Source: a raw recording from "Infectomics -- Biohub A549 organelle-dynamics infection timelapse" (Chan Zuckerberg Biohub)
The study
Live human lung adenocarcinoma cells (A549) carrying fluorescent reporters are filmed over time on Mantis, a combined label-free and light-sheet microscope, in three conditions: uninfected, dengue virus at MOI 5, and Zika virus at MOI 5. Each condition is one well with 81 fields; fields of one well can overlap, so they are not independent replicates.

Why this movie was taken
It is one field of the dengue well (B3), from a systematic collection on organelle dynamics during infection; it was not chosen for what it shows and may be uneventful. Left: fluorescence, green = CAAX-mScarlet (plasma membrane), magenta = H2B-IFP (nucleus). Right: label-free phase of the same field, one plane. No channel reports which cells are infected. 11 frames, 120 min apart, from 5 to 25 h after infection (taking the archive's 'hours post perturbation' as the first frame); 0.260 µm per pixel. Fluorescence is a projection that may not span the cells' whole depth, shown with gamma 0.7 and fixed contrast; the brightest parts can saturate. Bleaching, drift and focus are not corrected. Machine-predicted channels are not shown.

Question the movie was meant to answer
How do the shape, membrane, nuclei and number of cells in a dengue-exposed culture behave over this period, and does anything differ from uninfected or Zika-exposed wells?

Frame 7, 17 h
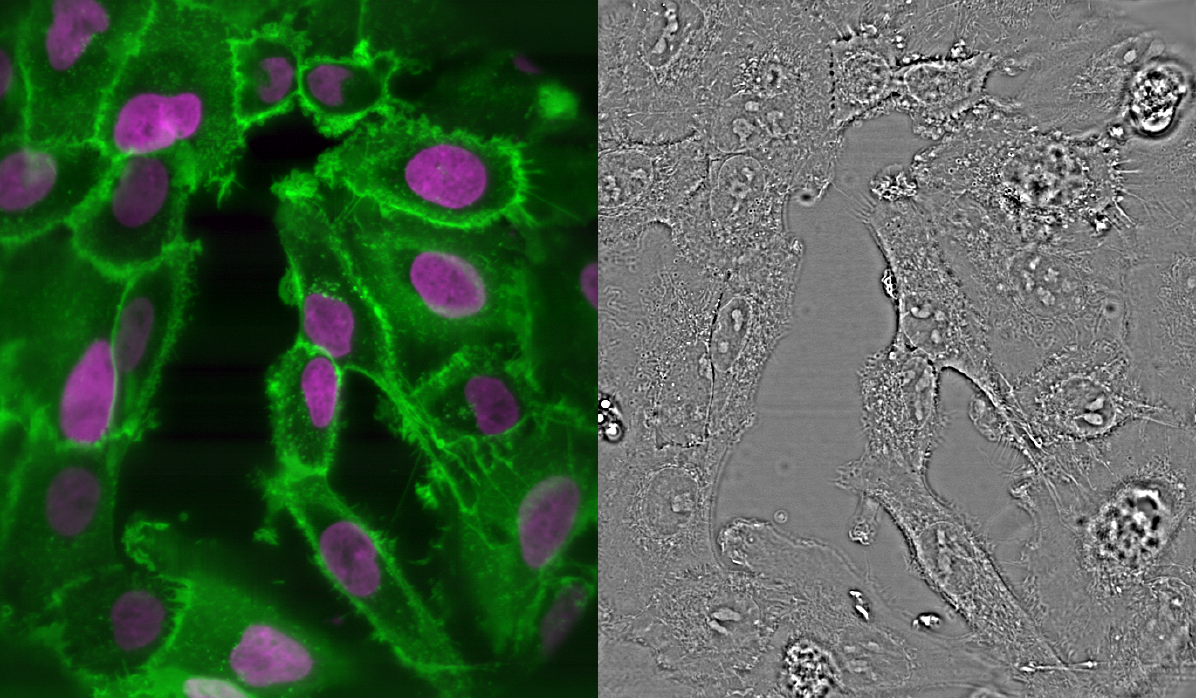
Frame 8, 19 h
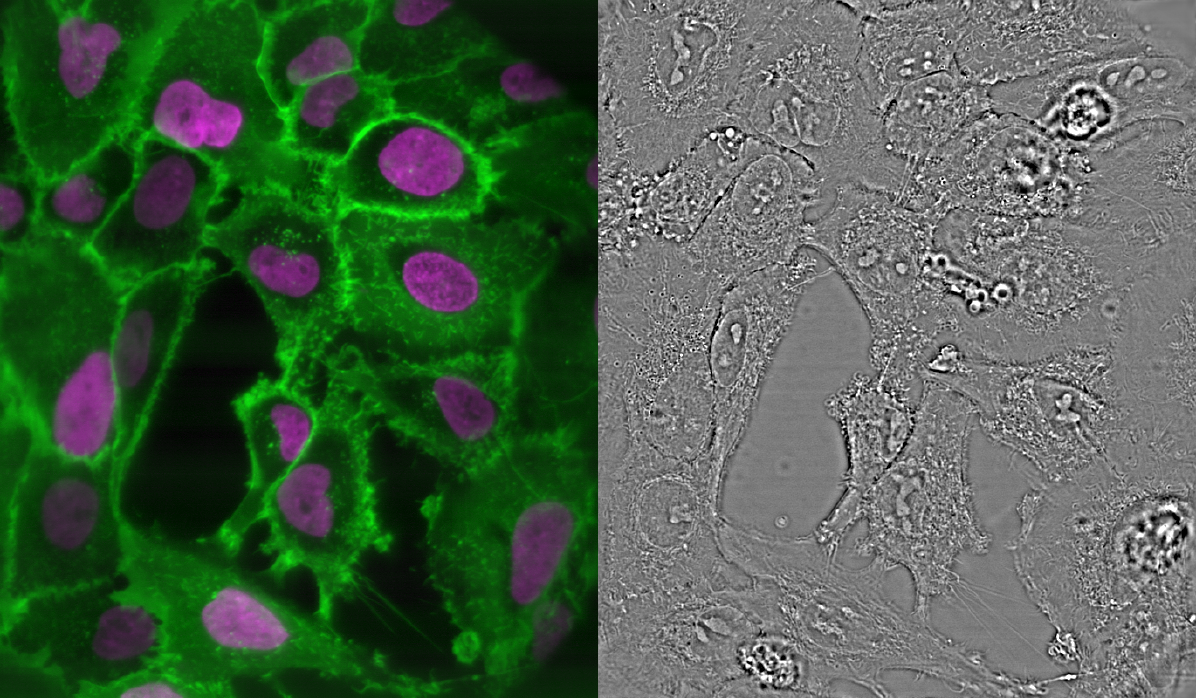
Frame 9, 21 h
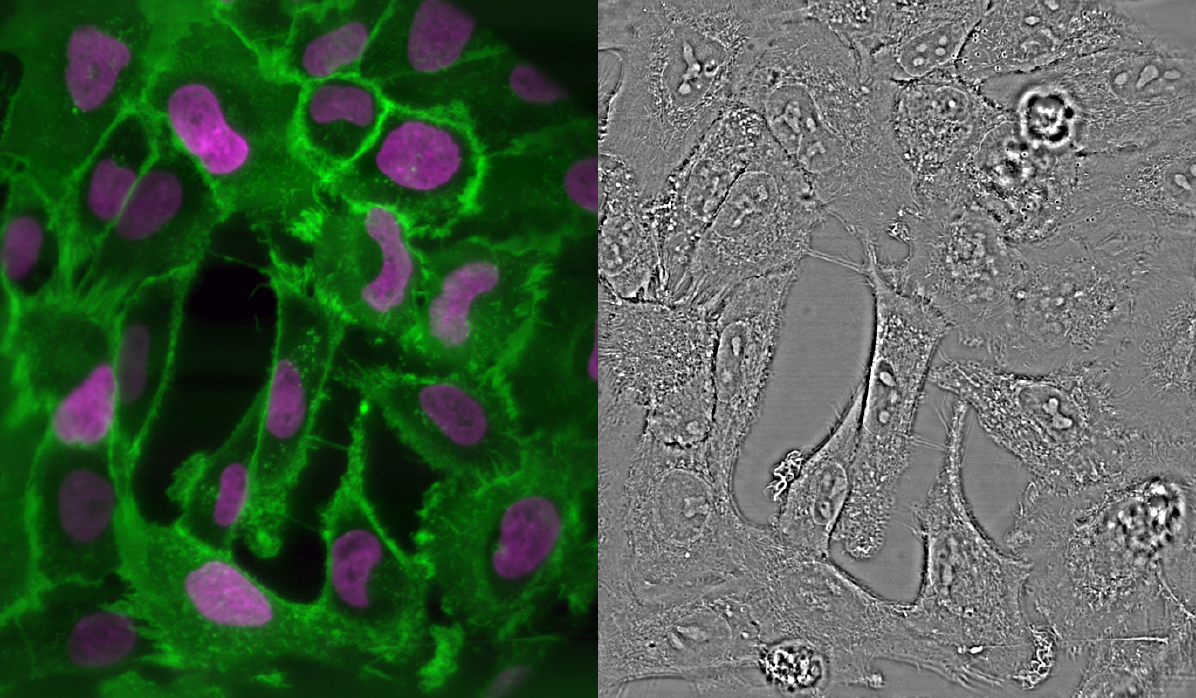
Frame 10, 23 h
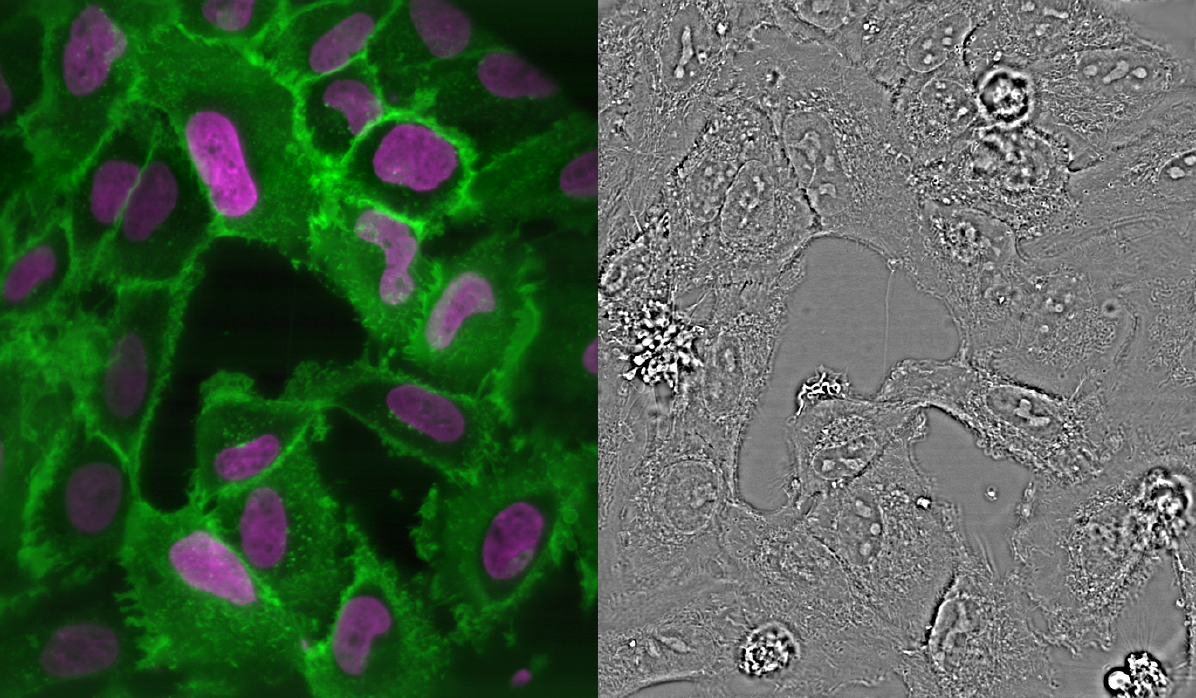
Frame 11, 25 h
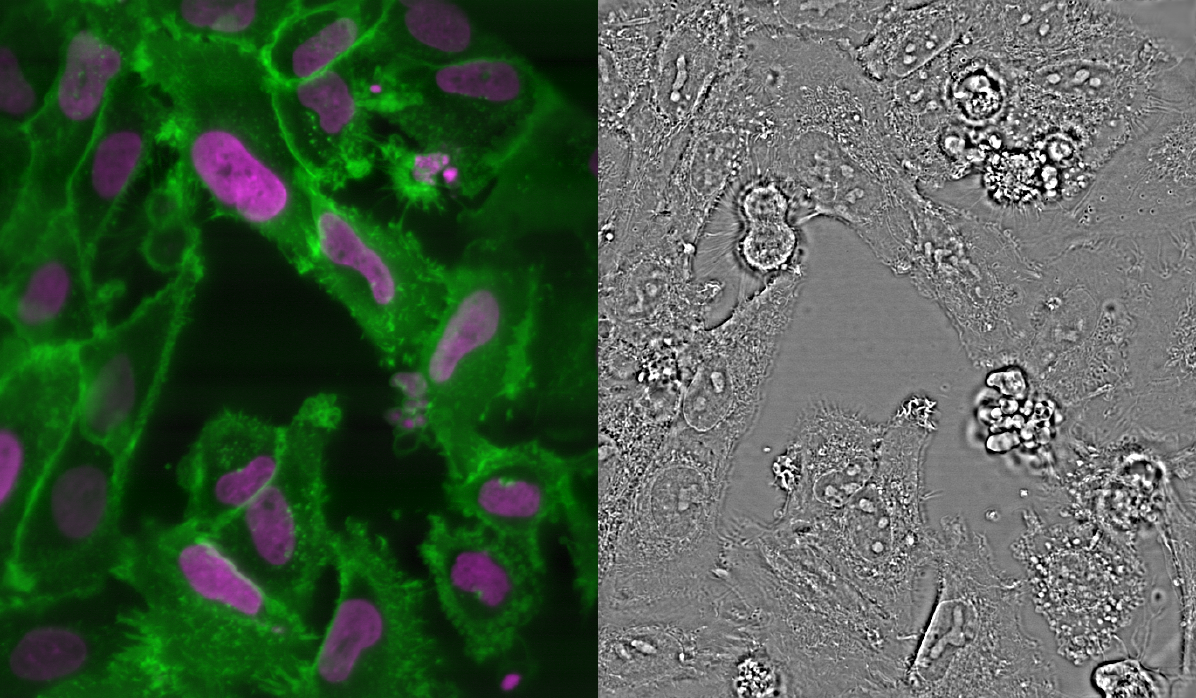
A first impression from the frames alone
Presumed sister nuclei reform as strongly bent, nearly parent-sized bodies, then straighten in parallel over about 4 h. Frames: one oval nucleus with coarse H2B (19 h) is replaced by two strongly curved nuclei with similar H2B level (21 h). Both stay bent at 23 h, one almost S-shaped, and are longer and straighter at 25 h. Both bend at once without obvious stretching of either cell body. The earlier presumed daughters at the top of the gap also had notched nuclei (17 h), and one notch persists to 21-25 h. Knowledge: nuclei reforming after mitosis can wrap around the spindle pole or centrosome and usually round up as they expand. Inference: bending may be a post-mitotic shape that relaxes unusually slowly, through weak lamina assembly or a persistent juxtanuclear organelle mass, possibly viral. Near parental size within 2 h suggests fast flattening or high ploidy.

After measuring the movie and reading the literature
One cell's daughters have large, bent nuclei
In one cell in the dengue well, division between 19 and 21 h is followed by two large, bent nuclei that partly straighten by 25 h; a similar bend is seen in one probable sister pair in an uninfected field, so the bend is not shown to be viral, and whether it lasts unusually long is untested.

What is missing comes first. No channel marks infection, spindle poles, lamina or filaments, the division falls between two frames, and no bent uninfected pair was followed to the end. Cause is untested.

What is seen is one event. An oval nucleus at the upper right of the gap shows coarse, prophase-like chromatin at 19 h (texture CV 0.12 to 0.20). At 21 h two curved nuclei lie in its place, and surrounding nuclei are otherwise accounted for, so they are very probably its daughters. Solidity is 0.77 and 0.85 at 21 h, 0.78 and 0.88 at 23 h, 0.86 and 0.92 at 25 h, against 0.98 for the parent. Straightening is partial, and the left nucleus changes only after 23 h. Each daughter has about 0.9 of the parent's projected area, the largest of 9 pairs; one unverified dengue daughter reaches 0.82, the rest 0.28 to 0.57. The projection's depth is unknown, so area, and less probably outline, could be altered by clipping or tilt. Membrane haze over the nuclei suggests flat cells but also occurs over straight nuclei.

The bend at first sight is not confined to the dengue well. At least one clearly notched daughter appears in 2 of 6 dengue pairs and 2 of 4 uninfected pairs. Both sisters are strongly bent in one uninfected pair, whose division is inferred from a rounded cell two hours earlier. In these four pairs 7 of 7 clearly notched nuclei have the hollow within 30 degrees of directly away from the sister, as a chromosome mass curved around its spindle pole would leave (established knowledge). Against this, weakly notched nuclei point in any direction, the notch in the main pair later drifts, and one badly outlined Zika pair would make it 8 of 9.

Duration is the open part. Two uninfected pairs round up within 2 to 4 h of first sight as far as they could be followed, so the slow straightening has not been shown to be normal. Nor is it shown to be viral: four other dengue pairs were not strongly bent at first sight. One Zika pair is round at 9 h, bends over the next 2 to 4 h and stays bent to 25 h, and one dengue-well nucleus bends and straightens with no division seen. Something beside the nucleus may do this; vimentin and flavivirus compartments are candidates from the literature only.

The nearest paper opened reports lobulated nuclei after faulty envelope reassembly. What remains new is a description of one pair.

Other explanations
1. Viral perinuclear compartment pushing on the nucleus (about 15% for this pair). For: one Zika pair is small and round at 9 h, one sister bent by 11 h and both by 13 h, and both reach solidity 0.75-0.82 later [15, 18, 21, 22, 26]; one dengue-well nucleus is bent around membrane puncta at 11 and 13 h and straight by 15 h with no division seen [17, 28]; flaviviruses gather ER and filaments beside the nucleus [30, 39]. Against: no infection marker; bent nuclei in an uninfected field; A relaxes rather than worsens.
2. Non-viral juxtanuclear mass (filaments, Golgi) bending the nucleus independently of mitosis (about 12%). For: same dengue-well nucleus [28], A549 vimentin result [38]. Against: both sisters bent together at first sight.
3. Projection or clipping of a tilted, folded or partly out-of-depth nucleus (about 7%). For: projection depth undefined, and mitotic cells do fall out of it (3002a daughters 29-40 µm2) [18]. Against: sharp edges and nucleoli over three frames [10].
4. Weak lamina or envelope assembly (about 8%). For: lobed G1 nuclei after YB-1 knockdown [29, 34]. Against: no visible micronuclei; no lamina marker.
5. Two pre-existing cells moved together (under 5%): lineage accounting and prophase texture speak against [9, 11, 26].
High ploidy as the reason for size is compatible with any of these and untested; the parent (238-260 µm2) is within the range of neighbours [9].

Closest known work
Nearest opened: PMC4350100 (passages): lobulated nuclei assembled at G1 after YB-1 knockdown in HeLa, from faulty envelope reassembly. Same: abnormal shape set at mitotic exit. Differs: perturbed cells, lobes, no relaxation course in the passages read. Left as new: only a single-pair description of bent, near-parent-sized daughters straightening over 4 h, without a mechanism.
PMC11647624 (opened, passages): vimentin in the concavity of dysmorphic nuclei (MDA-MB-231), and vimentin needed for TGFβ-induced dysmorphia in A549. Same: concave nuclei, cell line. Differs: stained fixed cells, no link to division in the passages read.
PMC10308086 (opened, passages): nuclei rounded just after mitosis, deformed as cells spread. Differs: model; this pair is bent at first sight.
PMC10754076 (opened, passages), PMC10766649 (opened, passages), PMC8699624 (opened, passages): perinuclear flavivirus compartments and cytoskeletal rearrangement; the passages read do not mention bent daughter nuclei.
PMC13761373 (not opened, abstract only): blebs form within 12 h of mitosis.

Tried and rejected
Automatic fraction of nuclei with solidity <0.90 per movie (main 26/148, dengue 2006 27/178, dengue 8000 4/133, uninfected 3/103 and 14/94, Zika 38/157): rejected as a test, because many are touching pairs, faint or dying nuclei, and cells recur across frames. Taken at face value Zika is highest (24%), and the two uninfected fields (3%, 15%) and three dengue fields (3%, 15%, 18%) overlap. Integrated H2B as DNA content: rejected, projection type unknown (daughters ~1.6x parent). Membrane haze as proof of flatness: downgraded, straight nuclei also reach 0.8-1.2. Failed cytokinesis: not supported, a membrane ridge and gap lie between the cells. Apoptotic body at 25 h: separate from the pair, both daughters intact. My first filing said no other pair approached parental area; dengue 2006 o2a (0.82, unverified) contradicts that and is now included.

